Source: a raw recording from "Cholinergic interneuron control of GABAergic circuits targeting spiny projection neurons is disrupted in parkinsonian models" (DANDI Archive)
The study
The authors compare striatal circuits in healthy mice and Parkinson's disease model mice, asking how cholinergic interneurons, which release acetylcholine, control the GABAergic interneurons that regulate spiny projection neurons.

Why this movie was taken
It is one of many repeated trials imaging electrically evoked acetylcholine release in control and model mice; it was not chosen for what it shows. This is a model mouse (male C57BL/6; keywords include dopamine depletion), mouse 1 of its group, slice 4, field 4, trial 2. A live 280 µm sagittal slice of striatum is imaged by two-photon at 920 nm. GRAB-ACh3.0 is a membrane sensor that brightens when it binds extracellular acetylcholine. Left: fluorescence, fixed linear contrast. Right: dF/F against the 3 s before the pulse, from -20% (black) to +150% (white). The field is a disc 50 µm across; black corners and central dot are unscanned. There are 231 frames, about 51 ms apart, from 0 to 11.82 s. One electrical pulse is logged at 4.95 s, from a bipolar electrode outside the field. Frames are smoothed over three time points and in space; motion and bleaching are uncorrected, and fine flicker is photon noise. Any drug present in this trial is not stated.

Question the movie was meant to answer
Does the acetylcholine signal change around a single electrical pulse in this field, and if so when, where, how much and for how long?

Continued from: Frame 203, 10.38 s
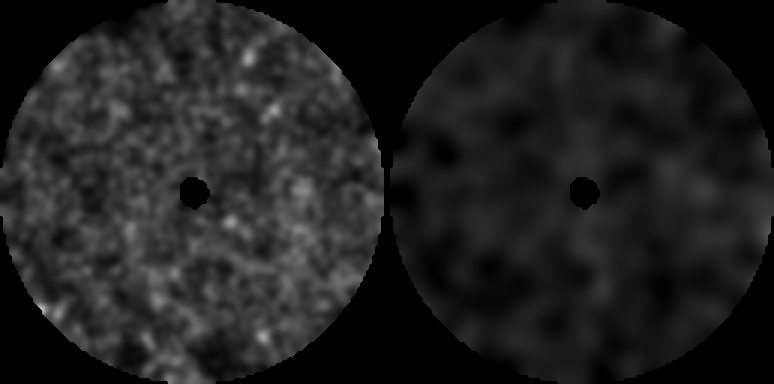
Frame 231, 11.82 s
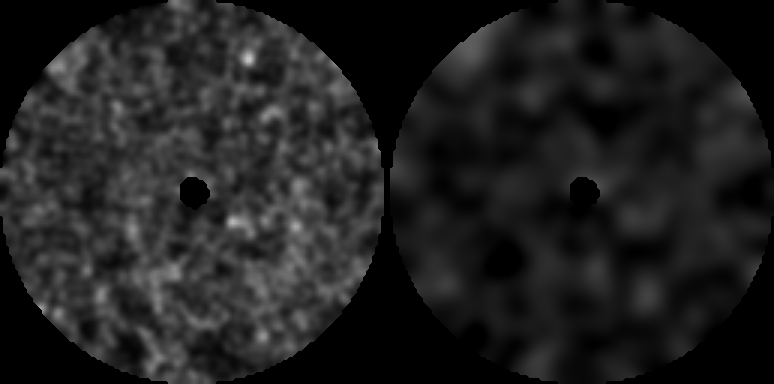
The striatal neuropil stays at rest to the end of the recording, almost 7 s after the pulse, with no late synchronised release. Acetylcholine signal ends about 4% below baseline, reached by a slow slide that began before the pulse, so it is probably bleaching or focus drift rather than a dip in tone. A patch at the upper-left edge reaches about 30-40% only in the last frame. That frame has no later scan to average with, so it is noisier, and the patch, with new dark spots elsewhere, is not good evidence of release from a nearby varicosity. The main sensor-rich puncta are back in their starting places.

Across the trial, one pulse evoked one field-wide acetylcholine transient: it peaked near 90-100% dF/F within about 100 ms, fell below half by about a quarter of a second and was about 90% gone by 0.9 s. The slice also jumped by about 0.8 µm and slid back over about 2 s, which distorts fine spatial detail but not the field average. Cholinergic axons in this model slice can therefore still release together, and clearance returns the signal to baseline. Whether dopamine loss altered the size or duration needs control slices and repeated trials.

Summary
In striatum, cholinergic interneurons supply most acetylcholine through densely branched axons, and acetylcholinesterase and diffusion clear it. GRAB-ACh3.0 follows this cycle with some lag. Until 4.83 s the neuropil rested, with no coordinated rise, only a slow slide of a few percent that is probably bleaching or focus drift. The 4.88 s rise appears to precede the 4.95 s pulse, but is probably evoked release carried backward by smoothing. The signal peaked near 100% dF/F at 4.98 s in the middle and at 5.04 s at the rim, as expected if many axon varicosities released together. The rim's lag probably reflects scan order rather than diffusion from a central source; other fields, including a control, show the same order.

The fall was close to a single exponential, halving about every 0.15 s until about 5.3 s, then slowed into a weak tail: about 11% at 5.55 s, 4% at 5.91 s and a few percent until about 7 s. Clearance and sensor unbinding probably shaped this decay; the movie cannot separate them. The slice itself jumped by about 0.8 µm at the pulse and slid back over about 2 s. Matching structures to their old positions leaves the field average unchanged, so the jump did not make the transient, but it did create false bright and dark patches. No second coordinated release followed to 11.82 s.

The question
Yes: acetylcholine signal rises around the single pulse. The movie answers clearly that there is one transient and roughly how large and long it is, but only partly its exact onset and fine spatial pattern. Rest is shown at 0.00-4.83 s, the rise at 4.88-5.04 s, the decay at 5.04-5.91 s and recovery at 5.91-11.82 s. The rise covers the whole disc, to about 100% in the middle and 95-100% at the rim, with a field average near 90%. It falls below half about 0.24 s after the pulse and below a tenth by about 0.9 s. Smoothing limits onset timing, and the displacement limits local detail. One trial cannot show a disease effect.

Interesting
1. The signal decays quickly and smoothly, halving about every 0.15 s. Release may be brief and clearance effective in this tissue. I am confident of the fast decay but unsure of its cause, since sensor unbinding contributes. In other slice work, acetylcholinesterase inhibition lengthens such signals with little effect on a single-pulse peak (PMC13449880). Partial acetylcholinesterase block here, with a tetrodotoxin control, would test it.

2. No abrupt field-wide dip or rebound follows the transient. Cholinergic interneurons may not pause together here, or tone may be too low to reveal a pause. Confidence in the absence of a large change is moderate; in its meaning, low. Cell-attached recordings during imaging, and a muscarinic antagonist to reveal tone captured by the sensor, would help.

3. Neuropil above centre stays at about twice the field average through much of the decay, while a patch low on the left stays weak, even after allowing for the slice's displacement and in frames that share no scans. Release sites or responsive sensor are probably unevenly distributed. Confidence is moderate that the differences are real and low as to their cause, because out-of-plane movement is not excluded. Averaging motion-corrected repeated trials, then applying saturating acetylcholine to map sensor response, would separate these explanations.

